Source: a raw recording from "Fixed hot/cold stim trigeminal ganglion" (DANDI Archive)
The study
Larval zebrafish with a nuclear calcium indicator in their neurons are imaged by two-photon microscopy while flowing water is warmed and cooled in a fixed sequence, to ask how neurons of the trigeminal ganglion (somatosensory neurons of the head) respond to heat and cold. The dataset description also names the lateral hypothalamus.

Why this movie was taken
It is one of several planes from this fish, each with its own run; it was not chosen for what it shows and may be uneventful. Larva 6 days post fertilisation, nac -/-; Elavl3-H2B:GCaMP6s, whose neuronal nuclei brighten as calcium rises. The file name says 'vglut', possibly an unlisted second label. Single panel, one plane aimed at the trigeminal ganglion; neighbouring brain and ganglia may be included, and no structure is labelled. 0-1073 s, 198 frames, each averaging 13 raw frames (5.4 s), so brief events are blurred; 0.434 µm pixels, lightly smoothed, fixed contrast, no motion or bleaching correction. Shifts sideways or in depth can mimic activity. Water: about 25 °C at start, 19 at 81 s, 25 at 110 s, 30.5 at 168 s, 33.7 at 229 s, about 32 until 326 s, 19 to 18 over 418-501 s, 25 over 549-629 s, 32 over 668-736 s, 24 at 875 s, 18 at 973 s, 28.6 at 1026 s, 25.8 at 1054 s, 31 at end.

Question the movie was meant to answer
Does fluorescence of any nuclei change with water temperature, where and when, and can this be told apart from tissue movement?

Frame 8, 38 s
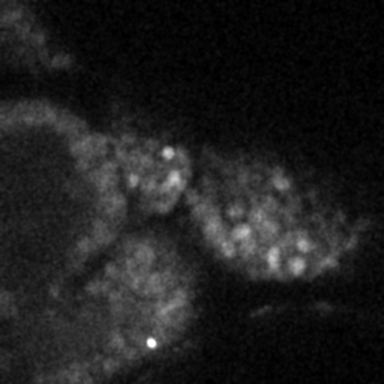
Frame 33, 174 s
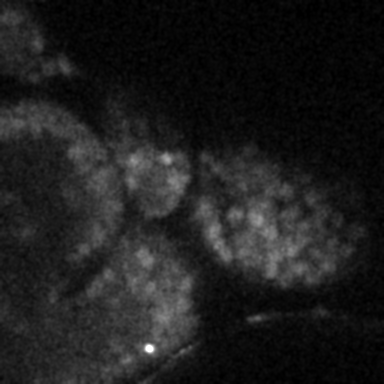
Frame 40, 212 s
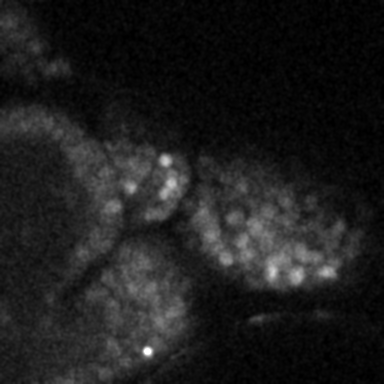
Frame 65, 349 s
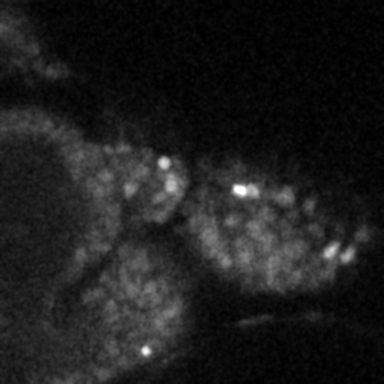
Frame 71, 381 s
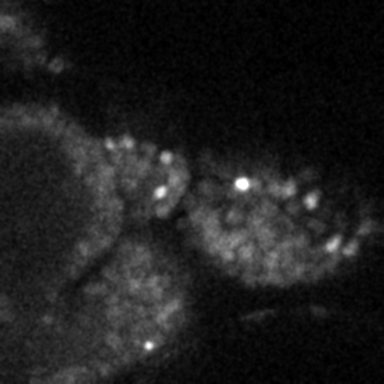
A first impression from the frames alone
The joint bursts may differ in membership: an inner neuron joins cooler bursts and a tip-side neuron joins warmer ones. Seen in the sampled frames: at 38 s (about 23.5 °C) and 1002 s (about 26 °C) the inner member of the lower group is bright while the tip-side member is not. At 212 s (about 32 °C), 245 s and 670 s (about 32 °C) the tip-side member is bright and the inner one is not. At 610 s (25 °C) all four fire strongly. The tip-side cell also lingers at 643 s and leads the 1062 s burst, already brightening at 1057 s as rewarming starts. A central neuron joins at 38, 610 and 1062 s but not at 212 or 670 s. Inference: what the notes treat as one group may be two overlapping sets, for example touch-driven cells and a heat-biased cell pulled into the same events. Membership could then separate movement from heat, which whole-group brightness cannot.

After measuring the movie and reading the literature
Ganglion bursts differ in which neurons join
In one larval fish, head sensory neurons flash together in short bursts, but some neurons are left out of particular bursts, and in this fish the mix tracks how fast the water is warming (or something that changes with it) at least as well as how warm it is.

What could not be tested comes first: no touch record, no tail record, no raw frame rate, no absolute depth, and no second fish with enough bursts. Cause is therefore open.

A few nuclei at the lower edge of the trigeminal ganglion brighten together in brief bursts. The first reader thought an inner neuron joined cooler bursts and a tip-side neuron warmer ones. After registration I scored five cells in all 16 bursts. Membership does vary: the inner cell joins 11 of 16. The tip-side cell joins 16 of 16 but is weak at 44 and 1002 s. One shared burst of varying strength cannot give this.

Temperature is a partial guide in this plane. The inner cell weakens with warmth (rho -.69), yet fires at 32.3 °C, and the tip-side cell is largest at 25 °C and unrelated to temperature (rho .08).

Focus is the chief worry, since position and texture follow temperature. It cannot explain the inner cell, silent at 245 s and bright at 256 s at the same position and temperature. It may explain some of the tip-side cell's weakness in the cold, where its resting signal falls too.

Two other planes of the same fish were separate runs. Their left-out cells joined 6 of 18 and 4 of 12 cell-burst chances during rapid warming, against 16 of 18 and 13 of 15 otherwise, while three comparison cells joined every burst. These cells were chosen after viewing traces. An unsupervised composition score follows warming rate (rho .83, .72; circular-shift p .015, .025), not temperature (-.05, .13). Planes 1 and 0 may share cells, so this repeats runs more than neurons.

Evidence against a clean warming-rate rule is real. Composition follows tissue drift rate even more closely (.96, .87), one key cell rests slightly dimmer before ramp bursts, plane 2 alone is not significant by circular shift (p .10), its 44 s burst is an exception, and two plane 0 non-ramp bursts lack a left-out cell. In plane 1 a texture-matched pair still differs (.02 against .27), but the best-matched plane 0 pairs do not.

I conclude that overlapping sets of neurons share these bursts in one fish, seen in three of three usable planes. That warming rate, movement kind or skin territory selects them is inference, and touch versus heat cells is a guess. The record has no analysis and I found no source paper. The nearest paper opened, PMC10423815, reports rate-dependent mechanical subtypes and unexplained spontaneous transients in larval trigeminal neurons; variable burst membership during temperature change is what remains new.

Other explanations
1. Focus drift. For: y position swings about 20 px and follows temperature; focus proxy rho .90 with T and -.64 with C-D index; composition follows drift rate (.96, .87); D's resting brightness falls from about .14 to .08 in the cold. Against: C is .01 at 245 s and .31 at 256 s at equal position and temperature. In plane 1 the local resting texture before the 654 s ramp burst matches that before 719 s (r .91, as high as within-group best .92/.90) yet cell 204,204 gives .02 against .27. In plane 0 matching was less clear: the best-matched pairs (r .96, .94) gave equal low amplitudes (.05/.04, .05/.08) and the next (r .93) .05/.23. Whole account .13; contributes to D .5.
2. Temperature level sets membership (first reader). Holds in plane 2 (rho -.69), not in planes 1 and 0 nor among plane 2's 11 hot bursts (rho -.25, p .46). .2.
3. One group with graded thresholds. C tracks burst size (rho .88, partly circular), but at 44 and 1002 s C exceeds A and D, and at 692 s D is .46 with C .06. .07 as sole account.
4. Movement kind drives the split. Brain decorrelation accompanies bursts strongly in plane 1 (mean -4.7 robust z), weakly in planes 2 and 0 (-.8, -.6), and does not correlate with composition (rho -.36, -.36, .34; p .18-.37). Weak test at 5.4 s averaging; .35.
5. Different skin territories rather than modalities. Untested, .3.

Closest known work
Nearest: PMC10423815 (opened, passages read). Larval zebrafish trigeminal afferents form two mechanical types, step-only and fast-ramp-plus-step, and show strong spontaneous calcium transients of unclear source. Same: larval trigeminal cells with rate-dependent functional subtypes and spontaneous events. Differs: mechanical stimuli, no temperature and no burst-by-burst membership in the passages read. Left as new: joint bursts whose membership varies during a temperature protocol.
PMC12222022 (opened, passages read): mouse trigeminal thermal-selective, mechanical-selective and polymodal cells; gentle touch and heat segregated. Differs: mouse, controlled stimuli, no joint bursts in the passages read.
PMC4179717 (opened, passages read): central gating of sensory input in self-movement in embryos; different cells, no temperature.
PMC5106201: abstract only; mouse DRG modality-specific subsets.
PMC5985529: not available, so unchecked; cited elsewhere as a model of heat-evoked swimming.

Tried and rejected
A phase-correlation call failed on software version, replaced by windowed cross-correlation. First burst lists for planes 0 and 1 missed bursts through a float-equality test, corrected in a check. Texture correlation to frame 113 was contaminated by a bright neuron. Plane 1 as a depth reference for plane 2 matched poorly (r .30), so there is no absolute depth. Brain x-jerk did not predict membership (within-burst p .16-.80). The pooled permutation (dT p below 1/4000, T p .38) ignores time autocorrelation and treats planes 1 and 0 as independent, so I do not rest on it.
Processing: 13-frame (5.4 s) averaging blurs order and could merge two events, or make a short event look weak; summing three frames did not change the split, but true simultaneity is untested. Smoothing and 384 px resizing can mix touching nuclei but cannot make separated nuclei C and D trade places. Fixed contrast clips only the brightest pixels. Linearising assumed the stated gamma.

